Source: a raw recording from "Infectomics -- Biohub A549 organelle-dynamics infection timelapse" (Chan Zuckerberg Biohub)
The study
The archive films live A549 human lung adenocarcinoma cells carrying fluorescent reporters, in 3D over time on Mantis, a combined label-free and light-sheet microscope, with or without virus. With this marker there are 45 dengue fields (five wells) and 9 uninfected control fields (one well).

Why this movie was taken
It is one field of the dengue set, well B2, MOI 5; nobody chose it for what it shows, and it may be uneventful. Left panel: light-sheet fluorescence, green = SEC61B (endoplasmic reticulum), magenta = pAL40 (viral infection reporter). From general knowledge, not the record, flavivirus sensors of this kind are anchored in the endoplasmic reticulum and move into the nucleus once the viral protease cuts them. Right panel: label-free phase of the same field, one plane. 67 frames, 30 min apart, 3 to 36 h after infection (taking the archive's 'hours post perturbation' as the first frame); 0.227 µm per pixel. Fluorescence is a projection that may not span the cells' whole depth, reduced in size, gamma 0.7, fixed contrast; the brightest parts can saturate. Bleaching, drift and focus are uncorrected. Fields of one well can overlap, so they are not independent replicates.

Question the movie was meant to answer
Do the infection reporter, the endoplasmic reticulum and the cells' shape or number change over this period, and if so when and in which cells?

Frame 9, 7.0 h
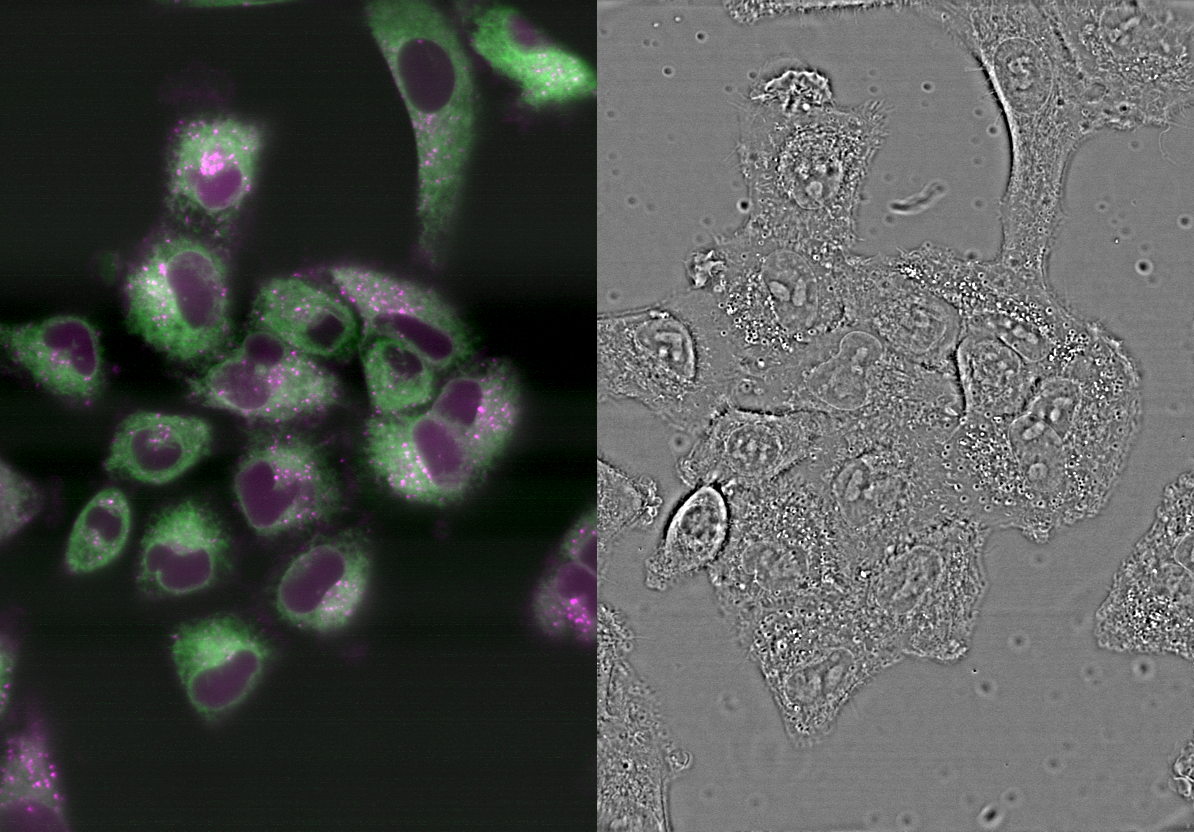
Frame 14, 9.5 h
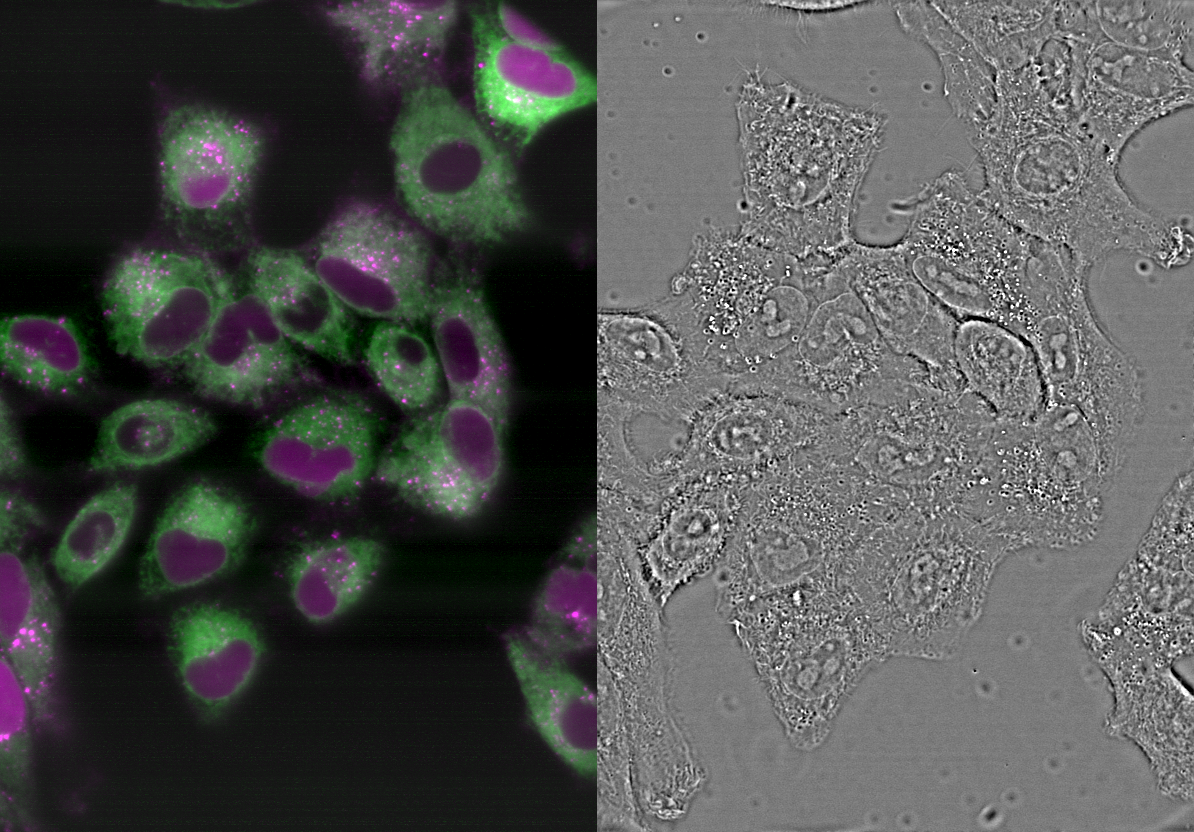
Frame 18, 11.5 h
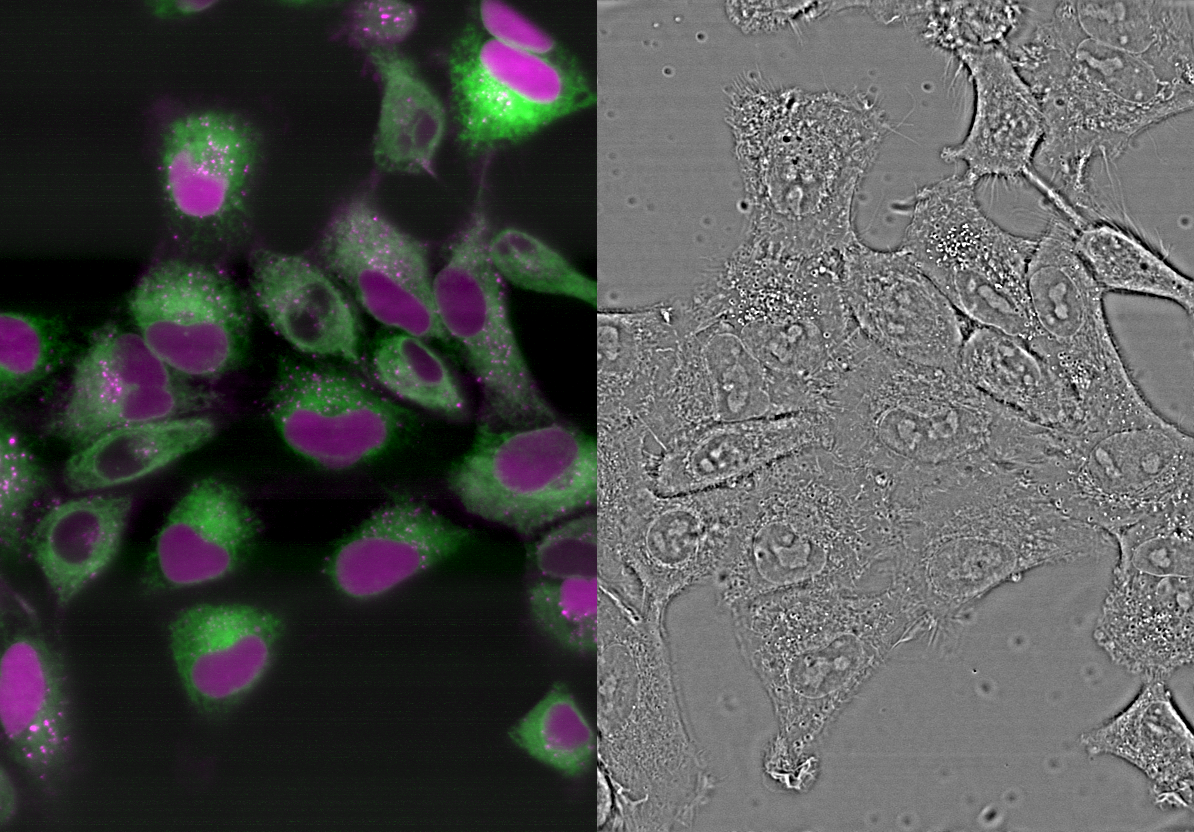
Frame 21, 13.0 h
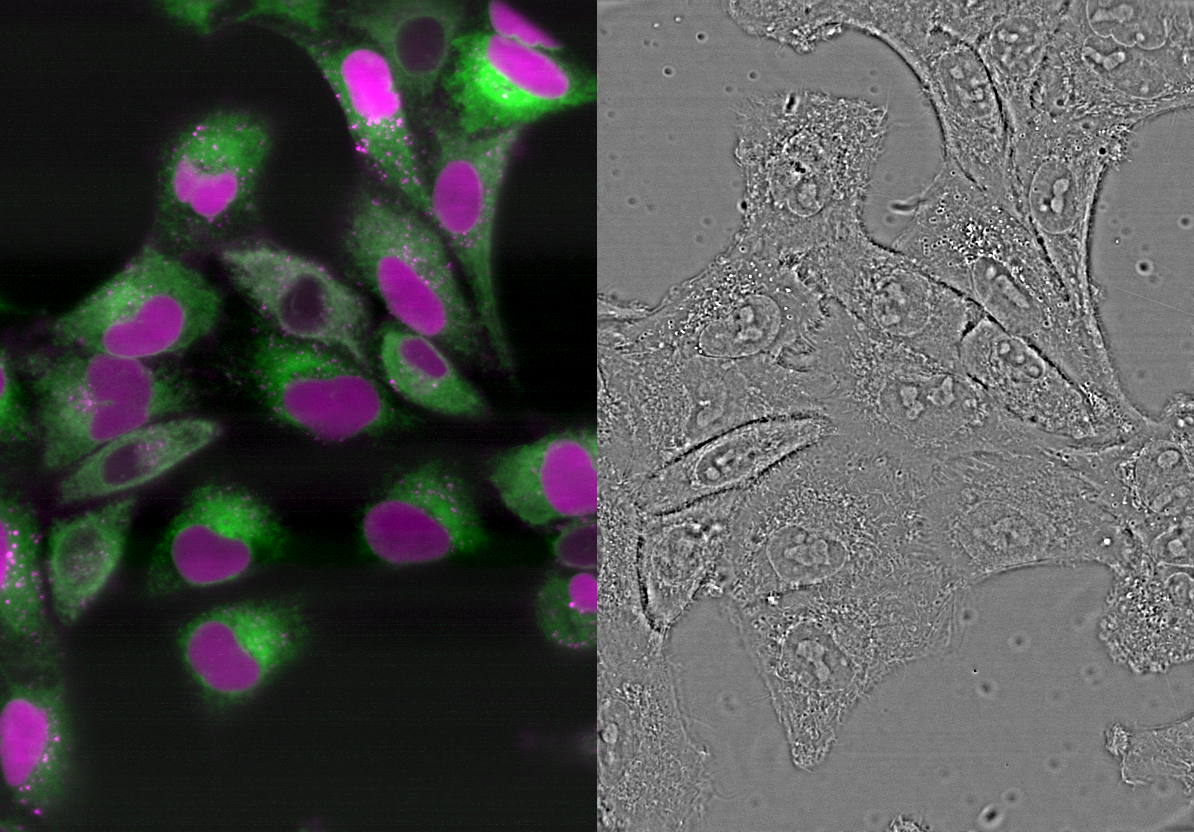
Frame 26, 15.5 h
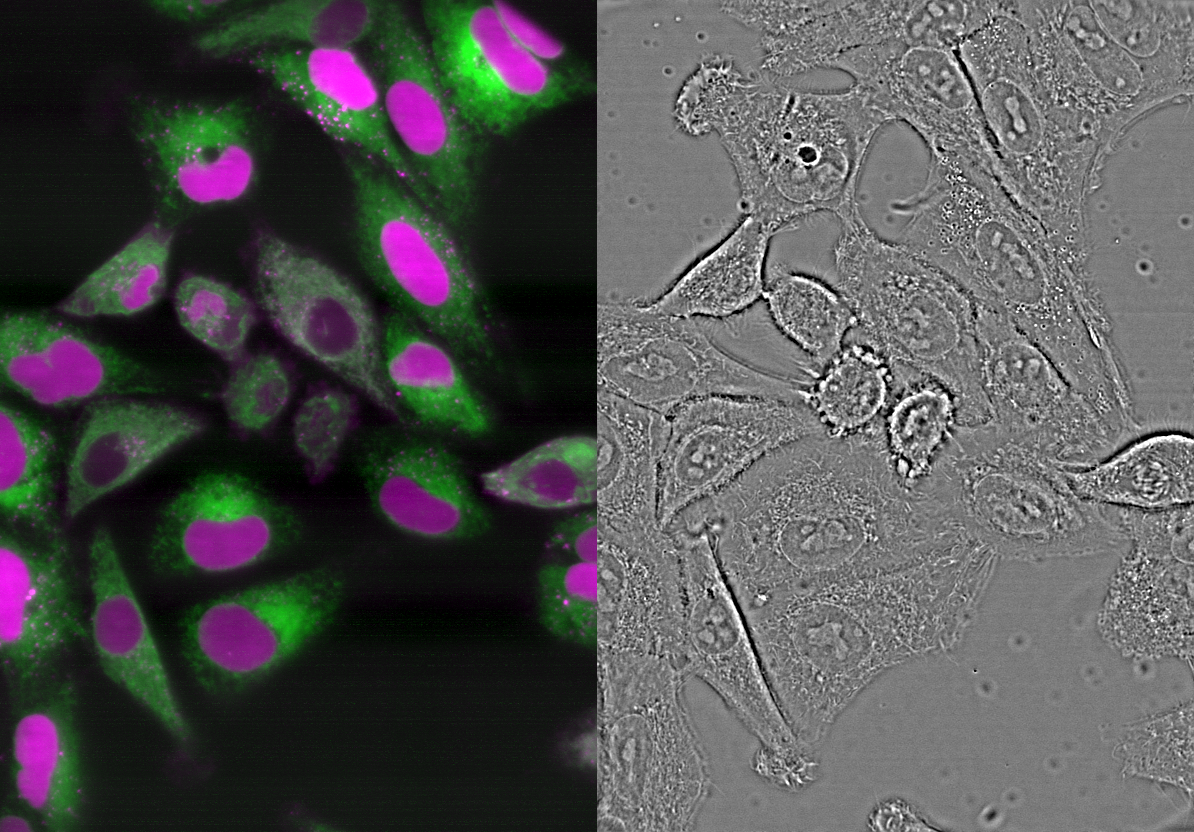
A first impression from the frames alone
The late-releasing sister divides at 25 h; the early-releasing sister never does. Seen: the late sister is mitotic at 25.0 h and two cells by 25.5 h, about 22 h after its birth. The early sister appears undivided to 36 h, more than 32 h after birth, with an enlarged intact nucleus and late honeycomb-like vacuoles in its cytoplasm. Inference: infection may slow or arrest the cycle in a way that depends on time since viral translation began. The notes' mitoses in responders would then be cells already committed to division when release started. This is one pair, and cycle lengths vary naturally.

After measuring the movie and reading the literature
One infected sister divides; the other does not
In one pair of sister lung cells in a dengue-treated culture, the sister whose infection sensor fired about 3.4 hours later divided 22 hours after birth while the other stayed undivided for 32.5 hours; whether the virus caused the difference is untested.

What is untested comes first. Nothing here tests cause, no marker reports cycle phase, and the controls are three fields of one well. The first reader's rule, that early sensor release stops division, fails in 4 of 4 early-signal neighbours whose births were not filmed: C, D, E and F all divided. C released slightly before B and divided within about half an hour of A.

The observation itself holds, in one pair. The mother divides by 3.5 h. Sister A is mitotic at 25.0 h and two cells at 25.5 h, a 22 h cycle; sister B has one nucleus in every frame to 36 h, 32.5 h after birth. Half-maximum sensor signal comes at 14.6 h in B and 18.0 h in A. B's nucleus grows from about 115 to 176 um2, reaching A's pre-mitotic size (171-185) only at the end. B's honeycomb is transient (about 30.5-33.5 h); the last vacuoles belong to an adjacent cell. The projection cannot create the division, which phase also shows.

Against controls the lag is unusual but not excluded. Of six uninfected families, four divided, with cycles of about 16-25 h and sisters about 1-4.5 h apart; two stayed undivided for as long as followed, about 24.5-28 h. The infected pair differs by at least 10.5 h.

Among newborns followed for at least 27 h or to division, 2 of 11 divided in three dengue movies and 8 of 9 in controls. These are 6 and 5 families, so the effective numbers are small. Five dengue newborns whose sensor reached half-maximum by 11.1 h of age did not divide; two that reached it at about 14.5 h did. Four others, with dim or slowly rising sensor and unmeasured onset, also did not divide. They fit slower cycling in infected wells but weaken the idea that late release permits division. No other split sister pair was found (0 of 2 movies).

My reading: infection probably slows or blocks the cycle of cells born near the time of infection (about 50%). That release timing decides which sister divides is less likely (about 30%). Ordinary variation explains this pair with about 35% probability, and a slow cell might release its sensor earlier. B was still growing, so slowing fits as well as arrest.

No paper accompanies the record. The nearest paper I opened, PMC9640912, times a DENV sensor in single cells; the passages read do not address division. Viral arrest of A549 is known for RSV (PMC3360651, abstract). What remains new is one sister pair with sensor timing attached, worth automated lineage tracking over all fields.

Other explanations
1. Ordinary cycle variation explains this pair. For: one pair; two of six control families were undivided for as long as followed (about 24.5-28 h). Against: the four control pairs that divided differed by only about 1-4.5 h, against >=10.5 h here. About 35%.
2. Arrest by time since release. Against: C reached half-maximum at 13.1 h, before B, and divided at about 26 h; D was bright by 15.5 h and divided at about 26 h; E and F, dimmer but rising by 10-14 h, divided at about 22.5 and 25.5 h. About 5%. 'Already committed at release' could rescue it but needs commitment about 10-13 h before mitosis; their births were not filmed.
3. Reverse causation: a slow or G1 cell releases the sensor earlier. Not excluded. About 7%.
4. Missed division or identity swap. Against: every-frame tracking in fluorescence, and phase at frames 43-50. About 3%.
5. Well, crowding or light differences. Controls shared the imaging and still divided late in crowded fields, but come from a single well, so a well effect on the comparison is not excluded.

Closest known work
Nearest opened: PMC9640912 (keyword passages), dual-fluorescent ER/protease reporter in DENV-infected U2OS cells. Same: live single-cell sensor translocation and time to half-maximum. Differs: the passages returned do not treat division or sisters. Left as new: sensor timing set beside division in a tracked sister pair, n = 1.
Abstract openings only: PMC3360651, RSV matrix protein slows A549 proliferation with G1 arrest; other virus, population data. PMC3966871, DENV-2 proteome in A549; no lineage data seen. PMC7018508 and PMC6303304, cycle-duration correlation in lineages or sisters, no infection. PMC3715512, influenza prefers G1 cells; parallel for reverse causation.

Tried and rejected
Thresholded nuclear area before release: dark nuclei merge with cytoplasm (areas up to 9,607 um2), so only post-release areas are used. Absolute reporter thresholds were not used to rank cells, because expression differs; by an absolute 0.25 the order is the same for A (17.4 h), B (12.8 h) and P (22.5 h).
Left out of the 11: the B3 bottom pair H (half-maximum 10.4 h, at the frame edge, undivided for at least about 25 h), P's sister (left the field at about 18 h), and the A3 grey pair born about 14.5 h (follow-up only about 21.5 h). A main-movie cell rounded in frame 1 later shows a lobed nucleus and did not divide before dying; its lineage is unclear and it is not counted.
No significance test, because families are few and sisters dependent.
Display and projection: a reduced, gamma-adjusted projection could distort reporter level and nuclear area, and saturation caps bright nuclei, but it cannot make one cell into two; A's division is also seen in the single-plane phase. A brief mitosis between 30-min frames would still leave two daughters, and B has one nucleus. Global intensity steps at frames 32 and 62 shift absolute levels: the first adds some uncertainty to A's half-maximum, but B precedes A well before it.

